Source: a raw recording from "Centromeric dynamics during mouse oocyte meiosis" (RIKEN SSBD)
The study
A collection of confocal time-lapses of mouse oocytes in meiosis, made to follow SUMO, PIAS ligases, Sgo2 (shugoshin 2) and PP2A at centromeres, and centromeric cohesion.

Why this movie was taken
It is one recording of many, of an oocyte expressing Sgo2-SunTag. Left: fluorescence, Sgo2-SunTag in green and H2B-mCherry (chromosomes) in magenta, a maximum projection of 10 planes 2.5 µm apart. Right: transmitted light, middle plane only. SunTag is generally a peptide array bound by a fluorescent antibody fragment, so diffuse green may include unbound probe. There are 141 frames about 2.1 min apart, from 0 to 293.9 min; 0.085 µm per pixel, field 30 µm. The meiotic stage at the first frame is not recorded. Limits: depth is lost in the projection, so overlapping signals may lie at different heights; images are smoothed, gamma 0.8, with fixed contrast per channel; bleaching is uncorrected; whole-field jumps are probably microscope re-centring; one frame is missing and black. Centromeres have no separate marker.
Question the movie was meant to answer (inferred): where is Sgo2-SunTag relative to the chromosomes, and does its signal or position change over the recording?

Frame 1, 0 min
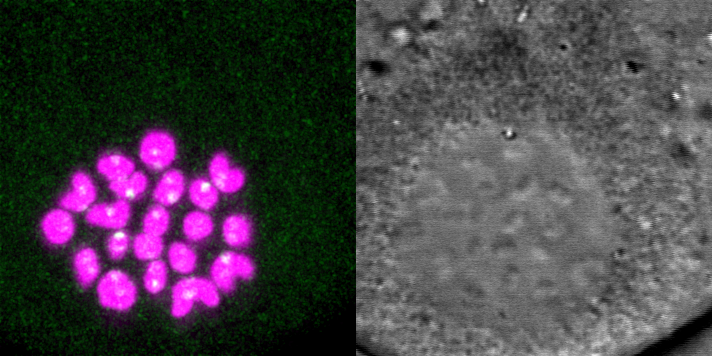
A mouse oocyte enters meiosis with 20 bivalents, each a pair of homologous chromosomes held together by crossovers and by cohesin along the sister arms. Work elsewhere shows that at anaphase I separase cleaves the cohesin subunit Rec8 on the arms, so homologs part, while Sgo2 recruits PP2A to centromeres, keeping Rec8 there dephosphorylated and resistant, so sisters stay paired until meiosis II. This recording follows where Sgo2-SunTag sits on chromosomes and whether it changes.

The oocyte is already past nuclear envelope breakdown: its chromatin is fully condensed into roughly 20 separate bodies, and transmitted light shows no nuclear rim or nucleolus. Several bodies are bent or two-lobed, as bivalents would be, so meiosis I is likely, though 20 sister-chromatid pairs in meiosis II would give a similar count. The chromosomes spread over about 18 µm within a zone cleared of cytoplasmic granules, probably the spindle region, close to the cortex. This could be prometaphase or a metaphase plate seen end-on; the projection cannot decide.

Sgo2 is concentrated in one or two small foci on many chromosomes, often near an edge, consistent with centromeres, though none is marked. The faint cytoplasmic signal may be partly unbound probe.

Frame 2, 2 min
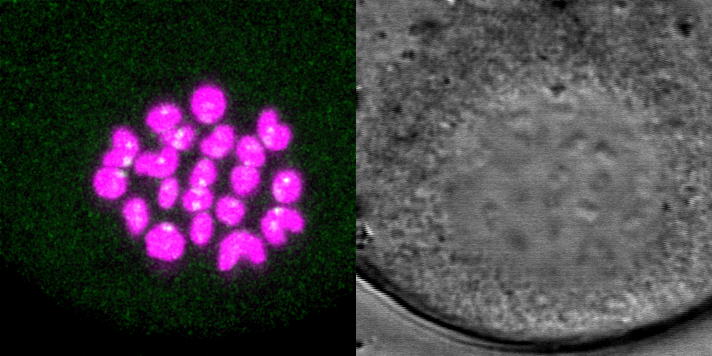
The chromosomes are holding their arrangement, with no sign of homolog separation, so the oocyte has not begun anaphase. Almost every body can be matched to its earlier self, and neighbours have moved relative to one another by no more than about half a micrometre. The cortex shifted along with the whole group, so that jump is re-centring rather than spindle migration. The small local movements could come from microtubules tugging on the chromosomes, but no spindle is labelled, and two minutes cannot separate a settled plate from slow prometaphase.

Sgo2 remains in compact foci, although which chromosomes carry the brightest ones has changed: a small oval body lost its bright cap, while the body beside it now shows two foci. This is probably not Sgo2 unloading and reloading, because a small focus can slip between planes 2.5 µm apart, especially after a re-centring. Paired foci would suit a bivalent's two homologous centromeres, but sister centromeres remain possible.

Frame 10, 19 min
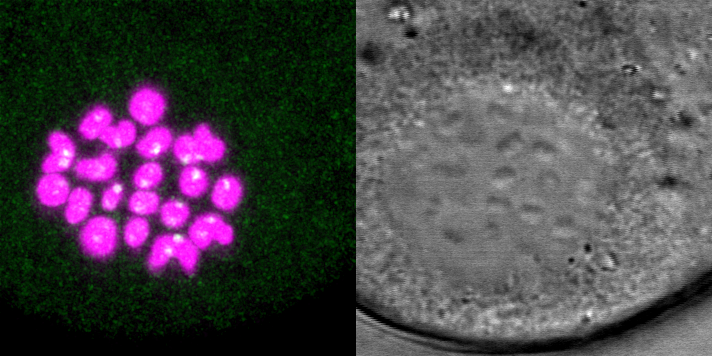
The chromosomes remain held together as one stable group. Over 17 minutes the group stays about 18 µm wide, and nearly every chromosome keeps its neighbours. A two-lobed chromosome moves inward by roughly 1 µm to meet the oval one beside it, while the central chain loosens by smaller steps. Such local shuffling without spreading or parting suits a plate seen end-on better than active congression, although movement in depth would be hidden. Anaphase has not begun.

Sgo2 repeatedly reappears at the same places: the focus at the bend of the horseshoe-shaped chromosome and the cap on a large round one each vanish and return between frames. This supports foci moving in and out of the sampled planes rather than Sgo2 exchange.

I now hold meiosis I less firmly. A focus at the bend could mark joined sister centromeres with splayed arms, as in meiosis II, but a bivalent viewed along the spindle axis could project the same way.

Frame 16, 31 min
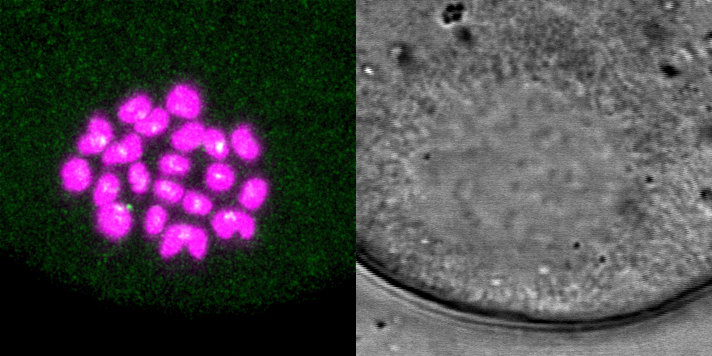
The oocyte is still holding its chromosomes together before anaphase. Over 12 minutes the group stays about 18 µm wide and most chromosomes keep their neighbours. The two-lobed chromosome that had met its oval neighbour draws back by nearly 1 µm, mostly in the first four minutes, and the oval one ends up against a different neighbour. Two already distinct bodies are moving apart here, so this is not homolog separation. Such reversals suit microtubules pulling on a settled plate, though spindle rotation or motion in depth could contribute.

Sgo2-SunTag also marks a small speck with no detectable H2B. It was already present at 15-17 min between the smallest chromosome and the large round one, is faint at 21 min and absent at 23, then persists from 25 min and ends against the large round chromosome. It is probably a probe aggregate or a free Sgo2 cluster. A centromere pulled from the small chromosome is less likely, since that chromosome keeps foci of its own while the speck is apart. On chromosomes, foci still flicker, with at most a slight dimming.

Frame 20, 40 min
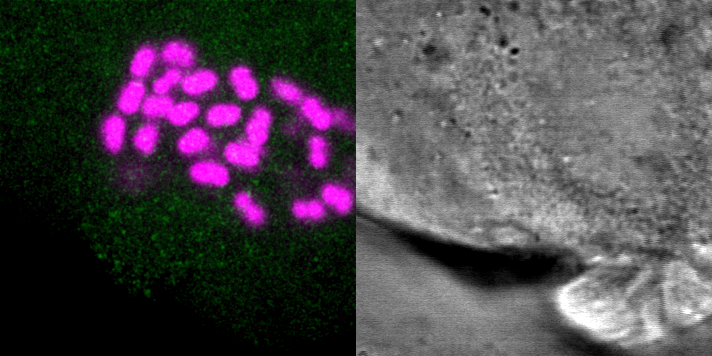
The oocyte enters anaphase I, and Sgo2 leaves the chromosomes as this begins. By 34 min the roughly 20 bodies have slimmed into shorter bars, some visibly cleft, and the brightest Sgo2 foci have lost about a quarter of their intensity. By 36 min about 30 or more crowded bars overlap in the same area, as if each bivalent had split, so the two sets probably still lie partly above one another. At 38 min H2B begins to blur at one side, and by 40 min the sets lie almost side by side, their visible centres about 10 µm apart. Movement across the view therefore dominates by the end, although tilt or rotation may add to it.

I now favour meiosis I again: mouse eggs normally arrest at metaphase II, and no activation is recorded.

Sgo2 foci are sparse at 36 min and essentially gone by 38-40. Diffuse signal does not fall, and the off-chromosome speck remains at 36 min, which argues against general probe loss. In other work most endogenous Sgo2 is also displaced from pericentromeres as oocytes leave meiosis I (PMC12436617). Release and degradation cannot be told apart here, and the disappearance does not prove that protection has ended.

The cortex looks folded, but a changed focal plane prevents calling this polar-body extrusion.

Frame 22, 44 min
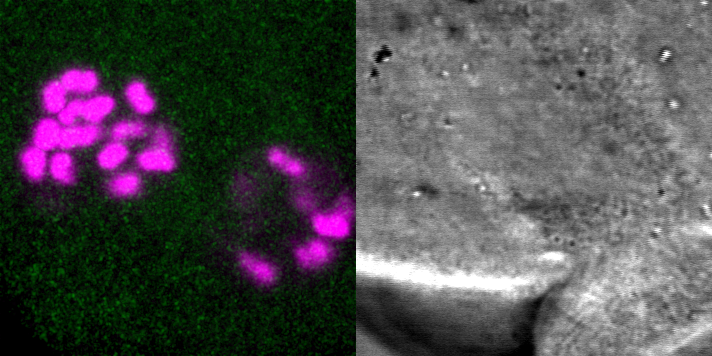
The oocyte is now clearly in anaphase: it has parted its chromosomes into two sets. At 40 min they lay almost side by side; by 44 min several micrometres of chromatin-free cytoplasm separate them, and their visible centres move from about 15 to 18 µm apart in the last two minutes. That is probably spindle elongation, perhaps with the axis tilting toward the image plane. One set packs tightly; the other, partly cropped, forms a ring, like an anaphase plate seen obliquely.

Sgo2 foci do not return, apart from one speck at 42 min that is gone by 44. Many chromosomes are sharply focused in both sets while diffuse signal persists, so real loss from centromeres now looks likelier than depth alone.

A cleft indents the cortex roughly midway between the two sets. Coarsely granular cytoplasm lies on the ring's side of it and clearer cytoplasm around the tight set. It is probably an early cleavage furrow, but these frames do not show which side will become the polar body.

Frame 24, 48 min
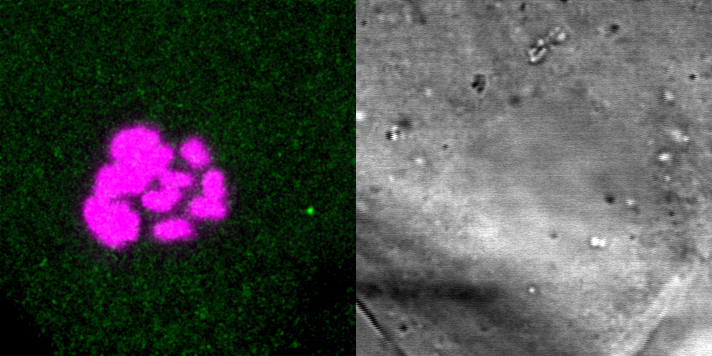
The oocyte is moving into late anaphase I, still driving its two chromosome sets apart. Matching the blurred chromosomes of the ring to their earlier positions, the sets separate by roughly another 3 µm by 46 min, consistent with continued spindle elongation. The ring also loses focus, so it is probably moving in depth too. By 48 min it is out of view, largely because the field has shifted.

The set that remains tightens only slightly, to about 12 µm across, but its outer chromosomes merge into an almost continuous mass while the inner ones stay distinct. This could be late-anaphase clustering, though tilt would also stack chromosomes in projection.

No Sgo2 foci return on these chromosomes. A bright off-chromosome speck persists at 46 and 48 min on the side facing the departed set, showing that compact signal is still detectable and strengthening the case for centromeric loss. It is probably an aggregate. Completed cytokinesis is not visible.

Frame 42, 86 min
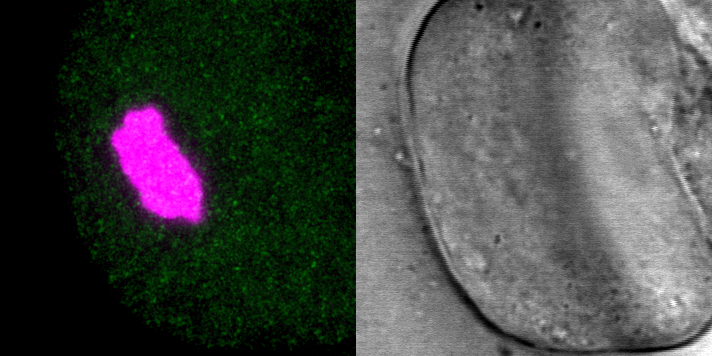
The oocyte moves from late anaphase into a telophase-like state, packing the visible chromosome set into one mass. Gaps between chromosomes close progressively from 48 to 67 min while the set still lies roughly face-on, so this clustering is probably real. The mass then narrows into a bar about 4 µm wide by 80 min, yet stays about 11 µm long, which suits a flat plate turning edge-on better than further compaction. Slight widening at 86 min suggests it tilts partly back.

The set now occupies a rounded, fairly clear lobe about 24 µm wide, with a boundary separating it from granular cytoplasm. This lobe is probably a large forming first polar body, and the granular side the oocyte proper. The lobe's far end is out of view, so completed cytokinesis remains unproven.

No Sgo2 foci return, although dense, bright H2B could hide weak ones; the off-chromosome speck dims at 50-52 min and is not seen later, while diffuse signal persists.

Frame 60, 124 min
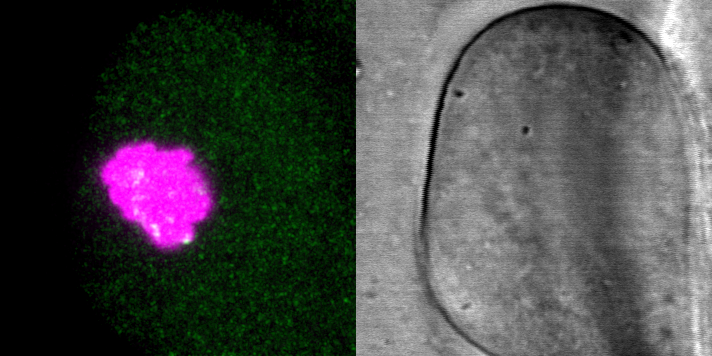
The oocyte is probably passing from meiosis I into meiosis II, with Sgo2 returning to the chromosomes. The mass lacks clear foci through 109 min. One or two faint ones appear at 111 min, more at 118, and several brighter ones lie mainly near its edges by 120-124, reaching about two-thirds of the brightness of the foci at 0 min. They emerge before the mass turns noticeably, and none showed when the set lay face-on earlier, so reloading is likelier than a changed view. These foci are probably centromeres.

Elsewhere, oocytes recruit Sgo2 again at high levels as they progress toward metaphase II (PMC12436617). In meiosis I, Bub1 activity places it mainly at pericentromeres and Mps1 activity at centromeres (PMC5612927); renewed kinase activity may act here as APC/C activity falls. New Sgo2 synthesis is also possible.

The mass widens slowly from about 5 µm, then more abruptly after 118 min to about 8 µm, as it turns. Tilt probably dominates, though loosening could contribute; individual chromosomes remain unresolved.

The surrounding lobe is roughly 30 µm long, large for a polar body, but from about 116 min fine lines also mark its inner side, so it still probably is one.

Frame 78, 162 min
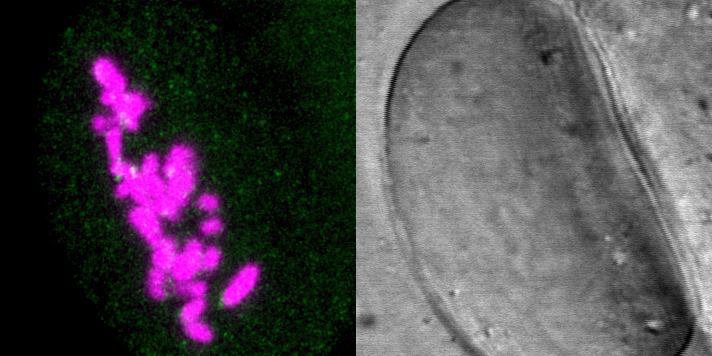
The visible set, now probably inside the first polar body, loosens and disperses its chromosomes instead of gathering them on a compact meiosis II plate. Grooves divide the mass by 130 min and lobes separate by 136. The set then lengthens from about 13 to 21 µm by 149 min and more slowly to about 25 µm, lying roughly alongside the outer cortex. A set only about 12 µm across when face-on cannot reach this length by rotation alone. Microtubules probably pull the chromosomes apart without holding them to a shared plate, but no spindle is labelled. The set does not split cleanly in two, so this is not an ordinary sister-separating anaphase.

The lobe is bounded on its flat inner side as well, making a polar-body-sized compartment, although a cytoplasmic bridge outside this plane remains possible.

Sgo2 persists as roughly ten distinct foci, some where chromosomes meet. The brightest stay near or slightly below the level reached at 124 min, so reloading stops short of that seen on the chromosomes at 0 min. Diffuse signal dims, probably partly through bleaching, so small declines in foci need not mean release.

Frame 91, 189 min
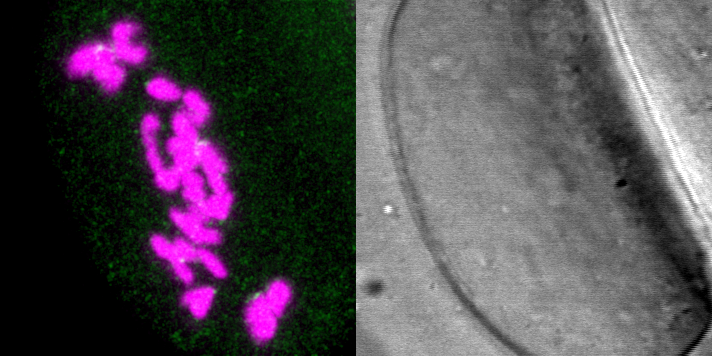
The compartment, probably a polar body, is still scattering its chromosomes, and some are now travelling alone. The connection at the outer end of the string is gone by 166 min. Chromosomes then rearrange repeatedly across that region, so by 185 min a small cluster stands about 3 µm from the rest; by 189 min a single chromosome lies in the gap. At the other end, a small body beside the main column by 176 min moves steadily away, covering roughly 6 µm in 13 minutes, and joins the already isolated chromosome. That persistent direction suits microtubule-driven transport better than drift, though no spindle is labelled. The whole set lengthens from about 26 to at least 31-32 µm by 174-183 min, when it reaches the edges of the field, then stops extending, with no division into two equal groups and no compact plate.

Sgo2 stays in weak foci, tending to dim slightly. At 170 min two face each other across a gap between chromosomes, and similar foci appear near that junction at 176 and 181 min. They may mark neighbouring or stretched centromeres, but individual sisters cannot be traced. Retained Sgo2 therefore does not show whether their cohesion is intact.

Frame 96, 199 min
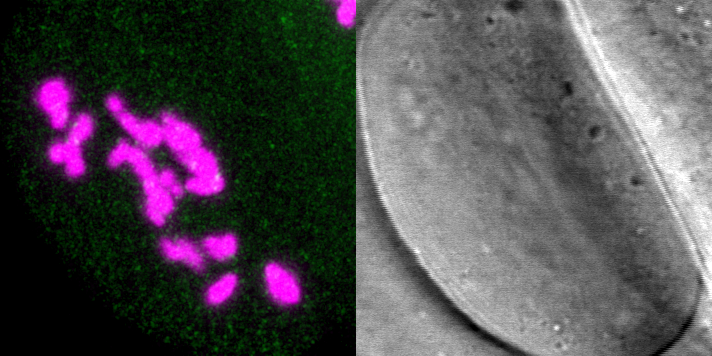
The visible compartment keeps scattering its chromosomes, now mainly sideways instead of along the string. The set stays about 30 µm long, but its middle opens into a loop by 193 min and two branches by 195–197 min, and some of these touch again by 199. The outer cluster stretches into a chain and separates into two small groups by 199 min, while several bodies stand apart at the other end. These uneven partings and re-contacts suit chromosomes pulled individually by poorly organised microtubules, though movement in depth could mimic some of them. No plate forms, nor do two equal sets.

H2B-labelled chromatin comes into view beyond the inner boundary from 197 min as the field shifts. It is probably the oocyte's own set, which would support calling this compartment the first polar body, although only its edge is visible and projection hides its depth.

Sgo2 foci still flicker at chromosome junctions and edges, without build-up. At 199 min they are fewer than at 197 but still present, including at the edge of the inner branch and in the outer cluster, so there is no sign of loss.

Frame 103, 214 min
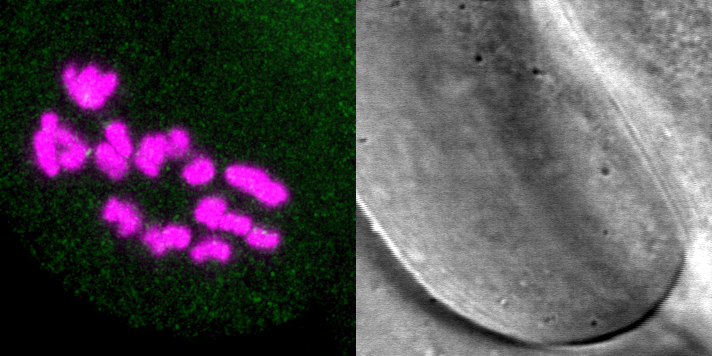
The compartment, probably the first polar body, reorganises its scattered chromosomes into a loose, open loop, still without a tight plate. By 204 min they form a dense row on the oocyte side and a looser outer one. The dense row then breaks up, quickly between 206 and 212 min, as a chromatin-free centre opens. By 214 min the whole set has shortened from about 29 to 24 µm, and clear cytoplasm several micrometres wide separates the rows. Chromosomes may lie around a central microtubule bundle, as in the early prometaphase belt of oocytes elsewhere. Sister separation is possible, but the rows are uneven and individual pairs cannot be traced; rotation may also contribute.

Sgo2 foci persist, strongest on the end cluster at 210–212 min, and one lies in a gap between chromosomes at 214. The chromatin across the boundary carries a brighter focus at 202–204 min before leaving view, consistent with Sgo2 reloading on the oocyte's own set too.

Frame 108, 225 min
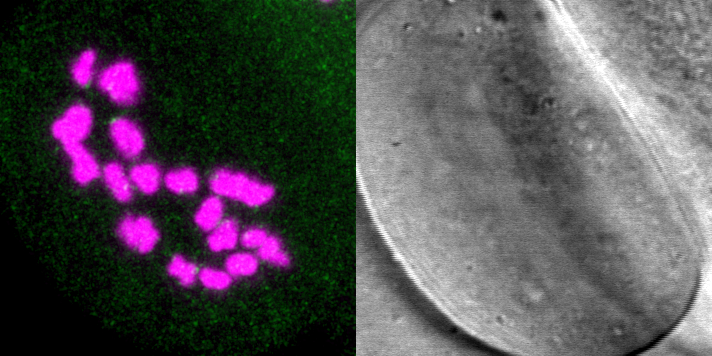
The compartment, probably the first polar body, keeps rearranging its chromosomes individually instead of forming a plate, although the set stays about 24-25 µm long. The row on the oocyte side resolves into separate, compact bodies, and the cluster at one end parts into a small and a large body, mostly between 216 and 220 min. One chromosome steadily leaves its row, shifts roughly 2 µm toward the opposite side and meets a chromosome there, bridging the loop by 225 min. That directed move suits capture by a disorganised microtubule array and weakens my idea of a lasting belt around a central bundle.

About 17-20 bodies are now distinguishable, close to 20 sister pairs and far from 40 separated sisters. Wholesale sister separation is therefore unlikely, though the end cluster's split could be a single pair or two overlapping chromosomes.

Sgo2 foci remain weak and flickering, at chromosome edges and junctions, without build-up. H2B reappears at the field edge on the oocyte side of the boundary at 225 min, again probably the oocyte's own set.

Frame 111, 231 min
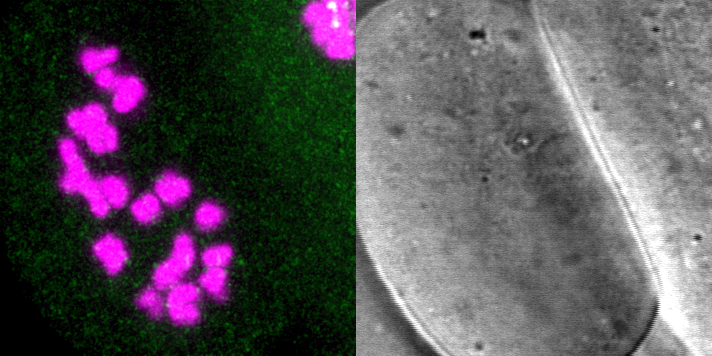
The probable polar body keeps moving chromosomes individually, while the oocyte's own set shows a striking contrast in Sgo2. As that set enters view, roughly 10 µm inside the oocyte, it forms a compact, partly cropped mass with several bright Sgo2 foci. The polar-body chromosomes, seen in the same frame at the same contrast, carry only weak specks, less than half as strong, and dimmer than their own foci at 124–136 min. Diffuse Sgo2-SunTag signal is about three times higher across the boundary. The polar body may have inherited too little protein or probe, or be unable to replace it, to keep its centromeres loaded. Weaker kinase recruitment, depth, or more bleaching of a small compartment that stayed in the imaged field could also contribute. This strengthens the case for Sgo2 reloading in the oocyte's meiosis II.

In the polar body, an elongated two-lobed body parts between 227 and 229 min, and its lobes are about 3-4 µm apart by 231. They could be separating sisters or two neighbouring chromosomes. The bridge across the loop breaks, other bodies regroup, and no plate forms.

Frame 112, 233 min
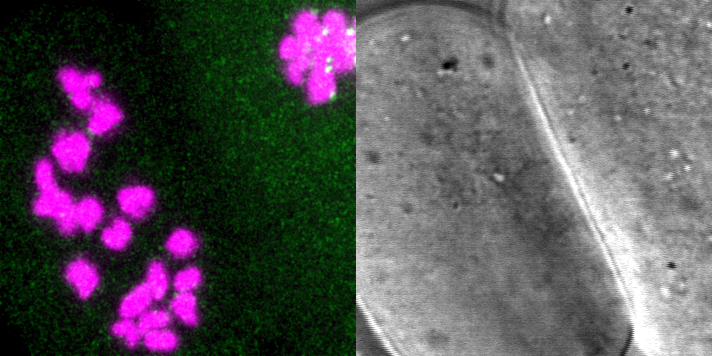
The oocyte's own set is now clear enough to show organised Sgo2 reloading: its chromosomes are clustered but separately lobed, and several bright foci lie among the lobes, with one near the tip of a chromosome projecting from the group. Foci at discrete places on many chromosomes suit centromeres, as expected in prometaphase II, when Sgo2 is known from other work to be present there. The lobes stand out more than at 231 min, mostly because a field shift exposes more of the set. A slight loosening or turn could add to this, but the set is cropped.

The probable polar body continues its uncoordinated rearrangement. Allowing for the shift, one mid-loop chromosome moves about 1 µm away from its neighbour, and a three-lobed cluster rounds up while an elongated body near the end divides by a cleft. Such small opposed moves again suit local microtubule pulls, or rotation, rather than anaphase. Its Sgo2 remains faint. Its rounded second end is now visible beside the oocyte, supporting a separate compartment.

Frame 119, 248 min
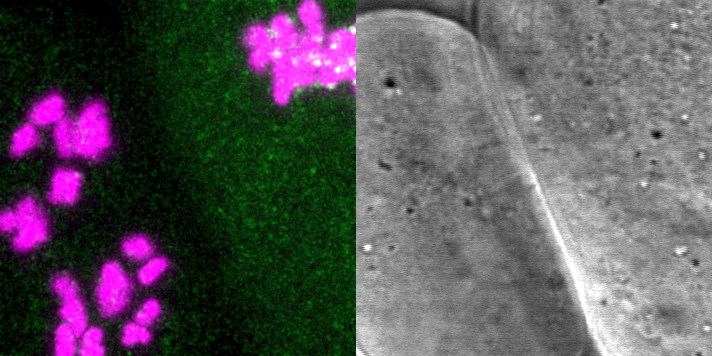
The oocyte's own chromosomes are opening out while their centromeres stay loaded with Sgo2, as expected in prometaphase II. From 239 min individual chromosomes project from the cluster, and by 244 min gaps separate them. The field shift reveals more of the set, but it does not explain gaps between chromosomes already in view. By 248 min many bright foci lie mostly within the central mass, and the outward lobes carry few. Mouse chromosomes are telocentric, so centromeres may be gathered toward the spindle with arms splayed outward; tilt or depth could give a similar view.

The probable polar body's loop comes apart. Two neighbouring mid-loop bodies travel in opposite directions, from about 3 to 7 µm apart by 239 min, and join different groups. They might be separated sisters, but their earlier pairing is untraced. Other bodies then merge and part, giving uneven clusters with no plate, so this still looks like uncoordinated microtubule pulling rather than anaphase II. Its Sgo2 remains faint, and the contrast with the oocyte persists.

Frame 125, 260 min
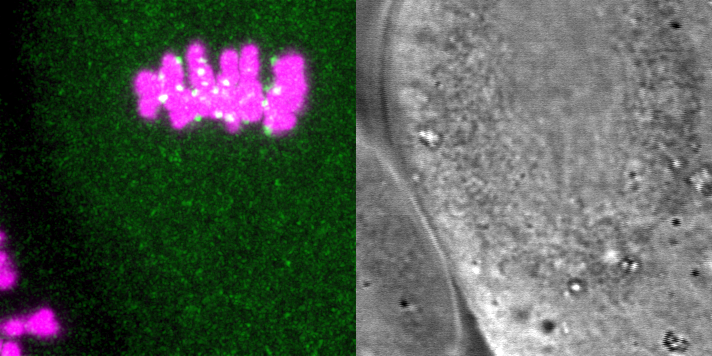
The oocyte is organising its own chromosomes into a bar-like plate, probably late prometaphase or early metaphase II. The set, cropped until about 256 min, is now entirely in view at roughly 15 by 8 µm, and by 258-260 min many arms lie side by side across the bar, like comb teeth. Much of the apparent lengthening is field shift, but the parallel arms in parts already visible suggest real alignment. At 260 min transmitted light, apparently at a new depth, shows a granule-poor zone with faint lines roughly perpendicular to the plate, probably a spindle.

Sgo2 stays in many bright foci, mostly within the bar between projecting arms, with some at its edges. This suits telocentric centromeres near the spindle equator with arms extending outward, strengthening my 248-min reading, but foci do not form a strict line and bi-orientation is unproven.

In the probable polar body, two adjacent chromosome bodies swing into an end-to-end rod by 254 min, which persists; Sgo2 remains faint and no plate is seen before most chromosomes leave view.

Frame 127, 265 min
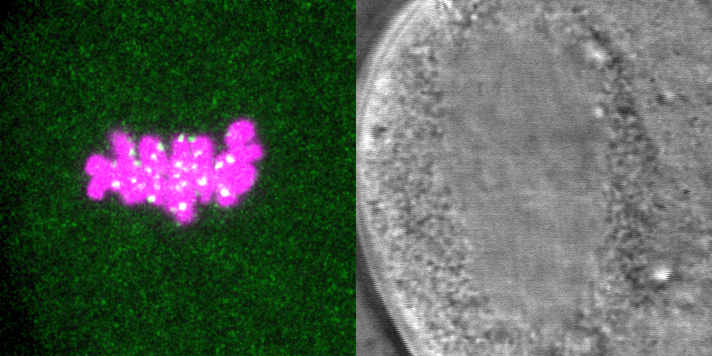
The oocyte is holding its chromosomes at the equator of what is now a convincing meiosis II spindle. A granule-free zone about 24 µm long and 13 µm wide comes fully into view alongside the cortex, and the chromosome bar crosses near its middle, spanning its width. This strengthens my 260-min spindle reading, although no microtubules are labelled.

The bar stays about 15 µm long, but alignment is unfinished. By 262 min a small bump on one side extends roughly 1 µm toward a pole and persists at 265, with a bright Sgo2 focus near its tip. A centromere leading the way would suit a kinetochore being pulled poleward. The arms on the opposite side look shorter by 265 min and one end breaks into lobes, so a turn of the plate may contribute.

Sgo2 remains abundant, but some foci sit near arm tips, so the centromeres are less neatly equatorial than I suggested. Late prometaphase II fits best, with no sister separation.

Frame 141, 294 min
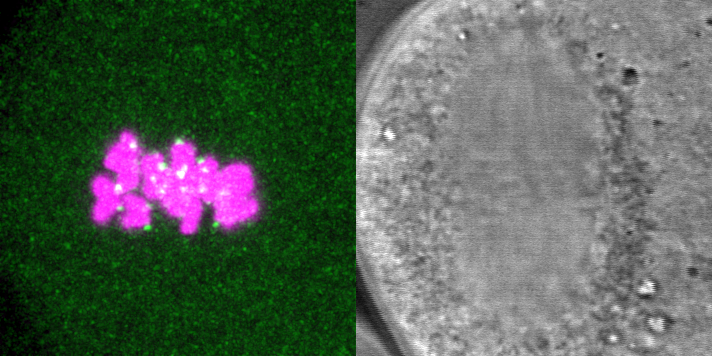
The oocyte keeps its chromosomes near the equator of the meiosis II spindle but cannot yet hold them in a steady plate. The bump I followed at 265 min has largely retracted by 269. Chromosomes at the ends of the bar then stray poleward, one with an Sgo2 focus on its pole-facing side from 271 min, and by 283 bodies stick out on both sides while the middle tightens to about 5 µm. They draw back partly by 290, but by 294 gaps split one end into small clusters and the middle widens to roughly 7 µm. This back-and-forth suits unstable attachments and ongoing correction, though plate rotation probably contributes. No two equal sets separate, so anaphase II has not begun.

Sgo2 remains at many sites. Slightly fewer foci are resolved in the last frames, probably through tilt, since the brightest stay about as bright as those at 0 min and diffuse signal holds steady. Several lie at or just beyond the H2B edge, perhaps on centromeres under tension. The recording ends with Sgo2 still loaded, after its loss around anaphase I and its later return.

